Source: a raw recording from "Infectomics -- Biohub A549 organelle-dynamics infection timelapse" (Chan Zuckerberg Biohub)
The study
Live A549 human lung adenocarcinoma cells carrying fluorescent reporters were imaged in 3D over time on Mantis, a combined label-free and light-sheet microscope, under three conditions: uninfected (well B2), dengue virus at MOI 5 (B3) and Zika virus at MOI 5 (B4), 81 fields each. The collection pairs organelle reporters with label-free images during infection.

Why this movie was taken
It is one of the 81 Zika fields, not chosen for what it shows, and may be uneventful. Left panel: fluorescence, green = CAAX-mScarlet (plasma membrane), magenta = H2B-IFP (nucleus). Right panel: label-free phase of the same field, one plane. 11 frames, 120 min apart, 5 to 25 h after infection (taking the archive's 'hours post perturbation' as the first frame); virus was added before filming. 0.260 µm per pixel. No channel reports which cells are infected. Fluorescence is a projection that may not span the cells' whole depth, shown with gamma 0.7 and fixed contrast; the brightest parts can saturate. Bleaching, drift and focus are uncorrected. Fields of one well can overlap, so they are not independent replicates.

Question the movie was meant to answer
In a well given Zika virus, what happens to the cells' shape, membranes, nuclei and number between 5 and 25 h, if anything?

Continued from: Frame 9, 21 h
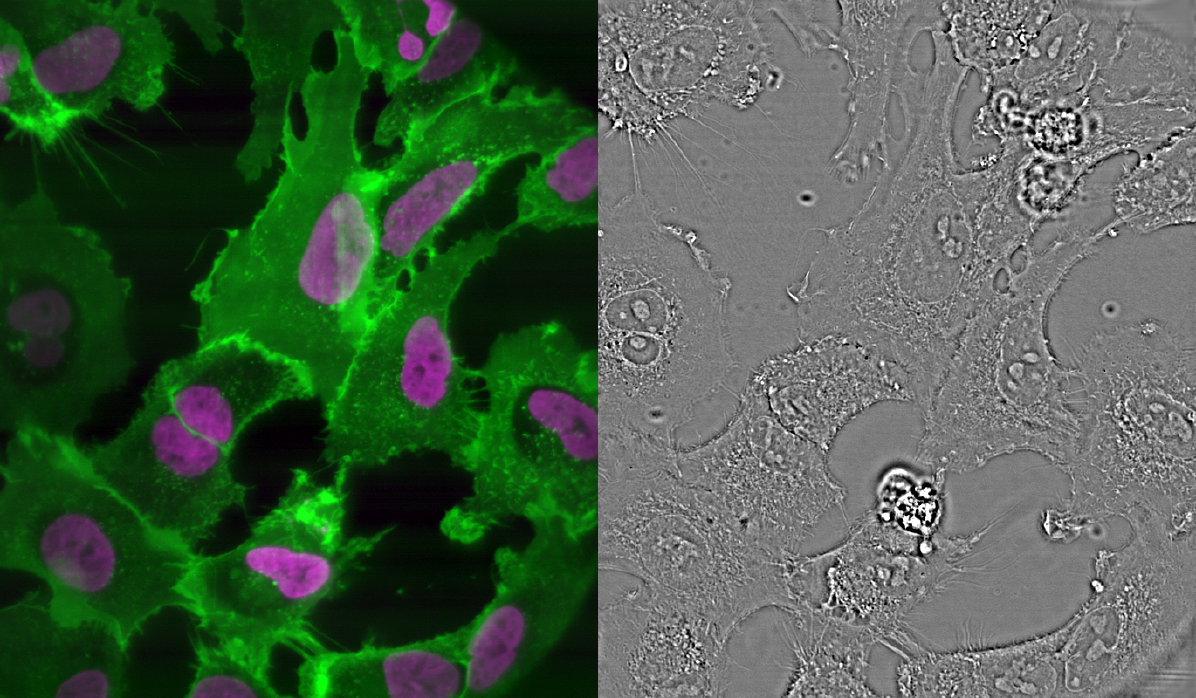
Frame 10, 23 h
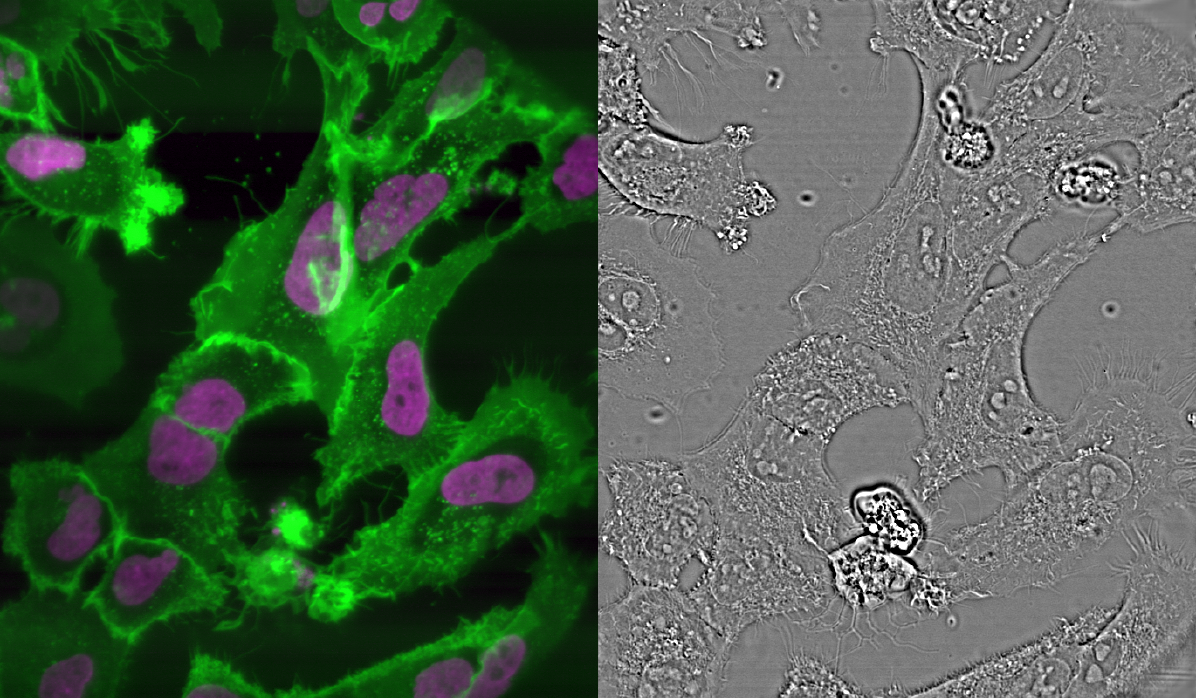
The cells are dying and dividing side by side. The survivor beside the first corpse has collapsed: where it lay spread with a bright nucleus, a second refractile, granular mass now sits against the first, with only faint H2B traces, and long retraction fibres mark its former footprint. This is probably apoptosis, and it makes the vacuoles at 19 h look more like early distress than the purely transient response I suggested, though they do not prove infection.

Beside it, a spread cell's single nucleus has given way to two smaller ones in compact, membrane-rimmed cells, each with about half the original H2B signal, so this is very probably another division between frames. The daughters seen at 21 h remain paired and intact.

The right-hand cell has crawled about 25 µm toward the corpses, its fringed rear trailing fibres, so motility persists. At upper left, a contracted cell with a bright nucleus has come in from the margin; its H2B is about twice that of the cell that withdrew there, so it is probably a different one. Its dense membrane tufts look granular in phase, either ruffles or blebs. The two small chromatin bodies at the top have moved together within a spread cell, favouring small nuclei over death fragments. An interior nucleus has taken on coarse, mottled H2B, possibly early condensation.

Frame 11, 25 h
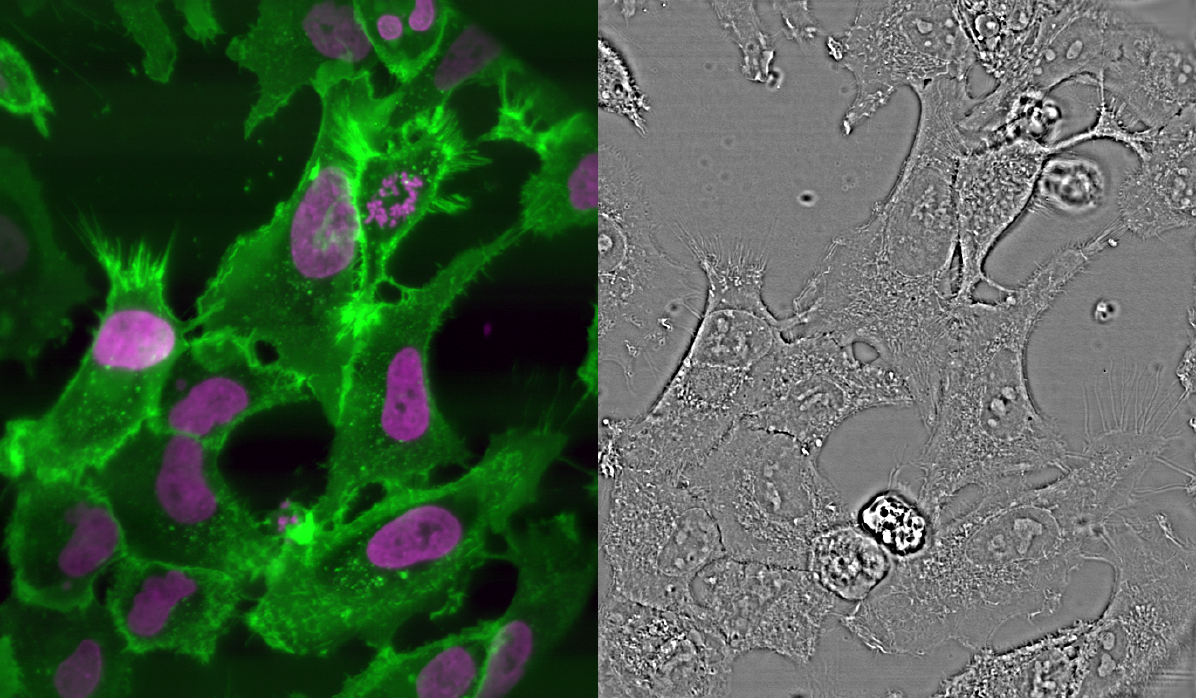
The population ends as it ran, still dividing and crawling while dead cells remain. In the upper sheet, an interior cell's intact, mottled nucleus has resolved into discrete chromatin clumps as its body narrowed, leaving radiating retraction fibres. This is most likely prometaphase, with chromosomes condensed and the envelope gone. Uninfected cells in this archive reach the same stage equally unrounded, and the unblebbed cell argues against apoptosis, though fragmentation cannot be excluded.

The contracted upper-left cell has probably crawled about 54 µm: the only similarly bright nucleus now lies beside the daughters born by 21 h, its trailing fibres pointing back. If so, its tufts did not signal death; its H2B total is higher than before, so the match is not certain. Those daughters have lengthened, and one has a small chromatin body beside its nucleus, perhaps a micronucleus. The mother already had a chromatin speck beside its nucleus at 17 and 19 h, so it may predate that mitosis. The pair from 23 h has flattened, supporting division. The right-hand cell has spread around the lower corpses, of which only the first keeps clear H2B fragments.

Over 20 hours, about three cells died but most kept adhering, migrating and dividing. Without an infection marker, those deaths cannot be assigned to Zika.

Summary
A549 cells form a loose sheet held by adhesions and cell contacts, and actin-driven ruffles pull individual cells into open space. From 5 to 17 h these cells repeatedly spread, contracted and exchanged neighbours. One contracted at 9 h and recovered by 11 h, another crawled in from the margin and had spread a broad lamella by 15 h, and gaps opened and closed. Several nuclei became lobed and smoothed again, including one deeply cleft at 11 h, probably under mechanical load. A different nucleus had two lobes from the first frame and became ringed by granules by 13 h. Three divisions are likely, by 13, 21 and 23 h: mitosis fell between frames, but each pair of nuclei carried about the H2B signal of its single predecessor. A cell with condensed chromatin clumps at 25 h is probably in prometaphase. One dead-cell remnant was present from 5 h. One cell collapsed with fragmented chromatin by 19 h, probably by apoptosis. Its vacuolated neighbour followed by 23 h, and another probably died near the upper edge between 19 and 21 h. The remaining cells kept adhering and migrating throughout.

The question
The movie answers partly: it shows what the cells did, but not whether Zika caused it. Shape and membranes changed continually, yet most cells kept ruffles, contacts and retraction fibres, with no sheet-wide collapse (5, 11, 15 and 25 h). Most nuclei stayed intact; the exceptions were the dying cells (19 to 23 h) and the mitotic ones. Visible nuclei stayed at roughly 17 to 20, but cells entered and left, so this is not a growth rate. New deaths appeared only from 19 h. In other work at MOI 1, infected A549 layers begin to round and lose impedance at about 24 h [PMC9431523], so the timing is compatible with infection but not specific to it. At 25 h, two other fields of the Zika well also hold refractile corpses, while none was evident in three uninfected fields, where nuclei increased from 14–19 to 21–26. This hints at extra death, but with one well per condition and few fields it is not a test. Infection status per cell and replicate wells are needed.

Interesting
First, the two-lobed nucleus gained a granule ring, its cell became broad and flat, and its H2B total fell to about a fifth between 7 and 21 h while tracked neighbours kept most of theirs. Its membrane signal also fell, by less. Bleaching alone is unlikely, though the H2B image blurred, so a flat cell lying partly outside the imaged depth could contribute. The lobes predate any change here, and uninfected fields contain similar nuclei, so they are not a virus effect. Reduced reporter synthesis under stress or infection is possible; I am moderately sure of the phenotype, not the cause. Viral envelope or NS3 staining with an ER marker, plus 3D H2B totals, would test it.

Second, the first corpse's neighbour developed large clear vacuoles at 19 h, lost most of them by 21 h and died by 23 h. This could be ER swelling, endosomal stress or corpse engulfment. Another field of the Zika well shows similar vacuoles beside a corpse at 25 h. The sequence is fairly secure, the link to death is not. Faster imaging with ER, lysosome and caspase reporters could separate these.

Third, the probable prometaphase cell at 25 h is narrow rather than rounded, but uninfected cells do the same. A recent daughter has a small chromatin body, perhaps a micronucleus, yet a chromatin speck already lay beside its mother's nucleus. Zika raises mitotic errors and micronuclei in neural progenitors [PMC5180086], but such bodies also occur in uninfected fields here, so a Zika effect is speculative. Minute-scale imaging, with error rates scored in infected and uninfected cells, would test it.

